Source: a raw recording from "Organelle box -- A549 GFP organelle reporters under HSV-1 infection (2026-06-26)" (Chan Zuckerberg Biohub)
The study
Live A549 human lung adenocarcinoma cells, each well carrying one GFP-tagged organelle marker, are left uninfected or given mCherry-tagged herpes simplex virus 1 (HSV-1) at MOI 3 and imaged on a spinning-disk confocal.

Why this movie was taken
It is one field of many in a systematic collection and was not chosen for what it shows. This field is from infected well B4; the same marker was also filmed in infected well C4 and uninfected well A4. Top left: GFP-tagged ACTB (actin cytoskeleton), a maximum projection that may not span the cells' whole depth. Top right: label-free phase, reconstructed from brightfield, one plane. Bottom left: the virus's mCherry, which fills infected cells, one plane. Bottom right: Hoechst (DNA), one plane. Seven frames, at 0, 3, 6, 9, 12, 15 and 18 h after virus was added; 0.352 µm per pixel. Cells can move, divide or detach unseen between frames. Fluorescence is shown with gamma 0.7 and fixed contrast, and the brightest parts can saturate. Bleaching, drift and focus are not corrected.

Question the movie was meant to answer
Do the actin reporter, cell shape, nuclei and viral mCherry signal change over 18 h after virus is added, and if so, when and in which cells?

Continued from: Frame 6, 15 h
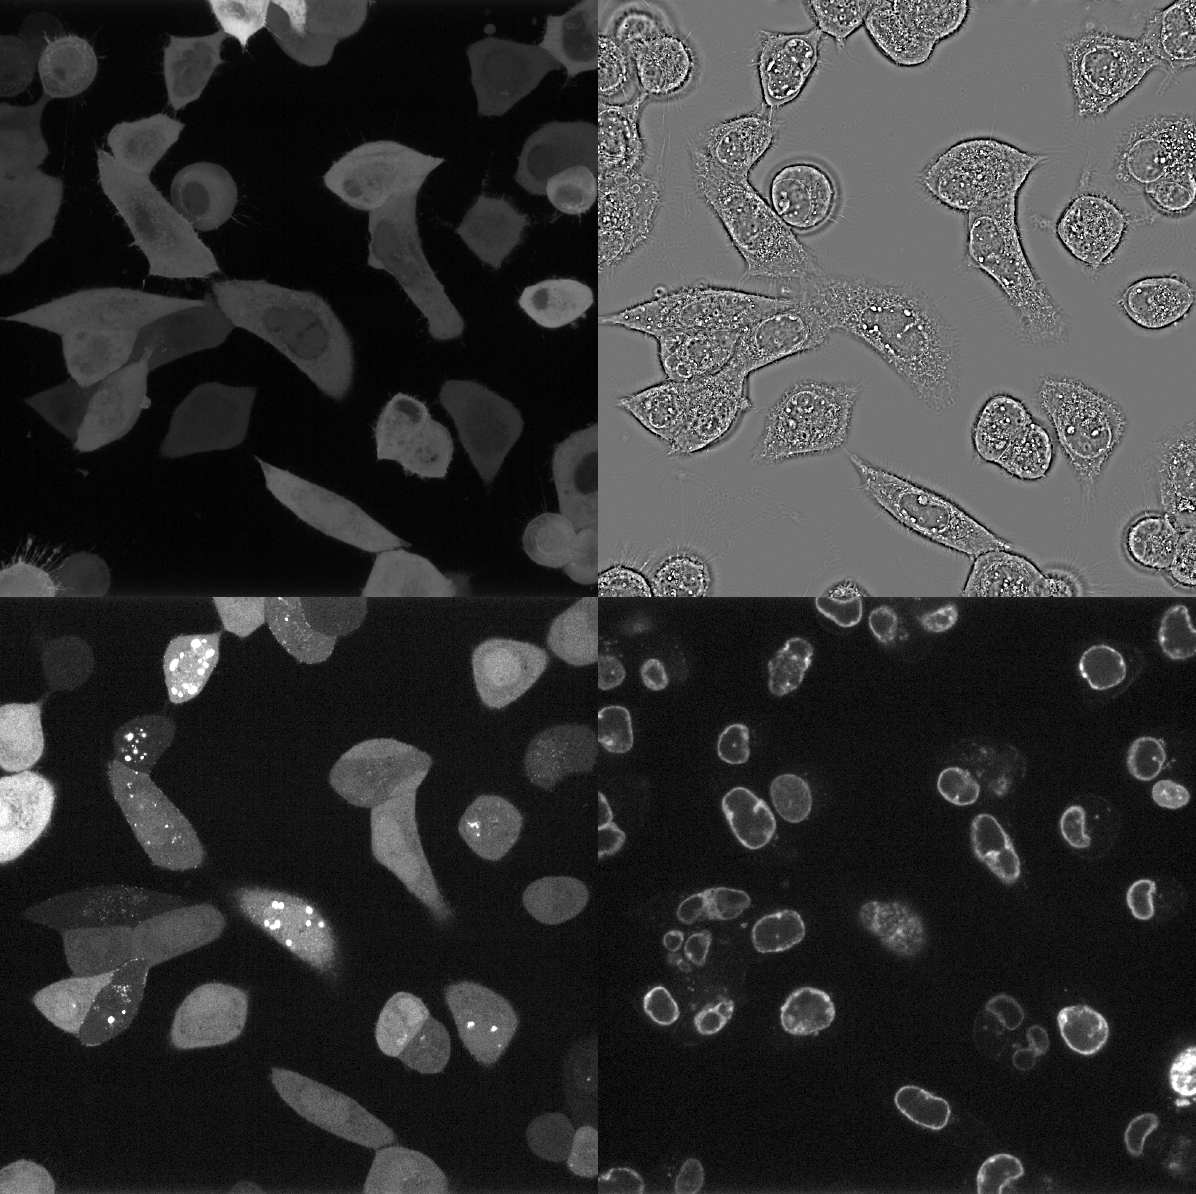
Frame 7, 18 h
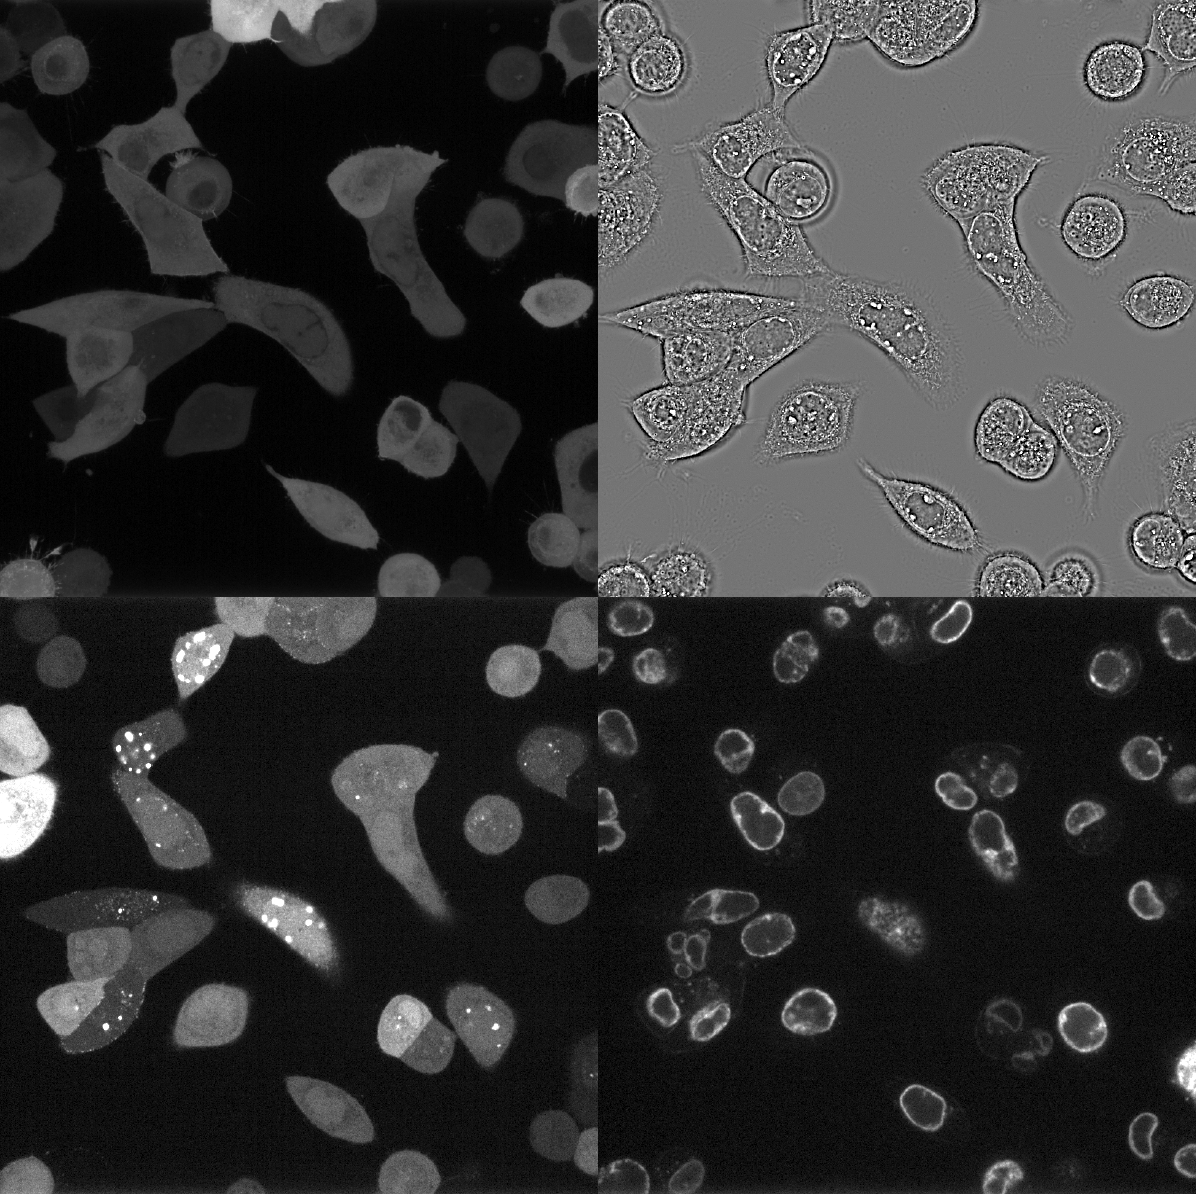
Several infected cells are now losing their spread shape, 6 h or more after mCherry appeared in some of them. The upper-right cell has rounded, and the spiky one below it has completed a retraction that began after 9 h, back to the 360 µm² of its 3 h contraction. The elongated, strongly ACTB-GFP-expressing cell has shortened, leaving a thin tail, as its lower neighbour rounded and drew apart from it. The elongated cell's nucleus became rounder too, its length-to-width ratio falling from about 1.7 to 1.3, probably as tension along the cell fell. The isolated cell that was positive from 6 h stays flat.

This second rounding fits late viral loss of adhesion. Uninfected A4 fields show no comparable loss: their cells are flat and cover 74–79% of the field, against 35% here, and conspicuous round cells there are mostly in mitosis.

Globules do not predict rounding: the central cell keeps its globules and stays flat, and the globule-bearing cell in the upper island has broadened. Expression is still spreading, with larger globules in the dim long cell. The upper-central pair now matches in mCherry but not in ACTB-GFP, which favours catch-up expression over fusion. Their round mCherry-dark neighbour in the upper island keeps uniform chromatin although it is rounded, so in single cells chromatin tracks mCherry better than shape or actin does.

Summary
A549 cells stay flat because actin cortex and adhesions hold tension against the substrate. HSV-1 is known to remodel nuclei for DNA replication, so this movie set two processes side by side. From 3 h some cells contracted, before viral mCherry was detectable, and by 6 h islands had broken up: cell cover fell from 63% to 43% of the field, then to 37% at 9 h, while uninfected A4 fields filled in. Several cells later re-spread. At 6 h mCherry appeared in a minority, with Hoechst pushed to rims and strands around voids, probably replication compartments. By 9 h most isolated cells expressed mCherry, and expression kept starting in new cells to 18 h. Bright globules, present as puncta in several cells by 9 h, were large and commoner by 15 h. At 18 h several infected cells rounded or shortened, including the elongated, strong ACTB-GFP expresser, while the isolated cell positive from 6 h stayed flat.

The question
Yes, all four change. Viral mCherry rises from 6 h, asynchronously, and chromatin margination accompanies or slightly precedes it: by 18 h nuclear rims are about 1.6 times brighter than centres, whereas in three A4 fields centres stay brighter. One round mCherry-dark cell in the upper island keeps uniform chromatin through 18 h. Shape changes from 3 h. Cover ends at 35–49% in three infected fields (two wells), from 54–75%, but rises from about 40% to 74–79% in A4, so the contraction belongs to the infected cultures. It includes mCherry-dark cells, so it is not set by reporter level; undetected early infection, signals between cells or the inoculum could explain that. Nuclear counts rise by about a third to two thirds in A4, with mitoses, but not here, where I see none. ACTB-GFP shows shifting spikes, rims and retraction fibres without collapse. Its typical level falls 26–37% in infected fields against 2–15% in A4, more than bleaching alone predicts; reduced host expression is possible, but thickness and changing cell populations confound it. A4 is one well of unknown mock treatment, and three-hour gaps limit timing.

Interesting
1. Large mCherry globules form in some cells, while equally or more strongly filled cells have few or none (15, 18 h). In the central cell they match refractile bodies in phase. They could be viral protein aggregates, condensates or assembly sites. I am confident they differ between cells, but not of their nature. Identifying what carries the tag, z-stacks, FRAP and capsid staining would test this.

2. Touching cells run out of step: the upper-central pair converges in mCherry (9 to 18 h), while the contracted pair, similar at 9 h, differs by 12 h. Genome dose, entry time or host state could explain it; in other HSV-1 infections, onset varies by more than 3 h between cells (PMC5671993). I am fairly sure of the difference, though one plane confounds thickness. Genome FISH with ICP8 staining, and neutralizing antibody after entry, would test this.

3. Contraction comes before detectable mCherry and is partly reversible: some cells re-spread as mCherry rises (6 to 9 h), and one then rounds again by 18 h. HSV-1 tegument proteins pUL7 and pUL51 stabilize focal adhesions and delay rounding (PMC5215335), so later viral proteins might help cells re-spread. I am sure of the sequence, not the cause. Mock inoculum and UV-inactivated virus, filmed every few minutes with paxillin labelled, would separate these.

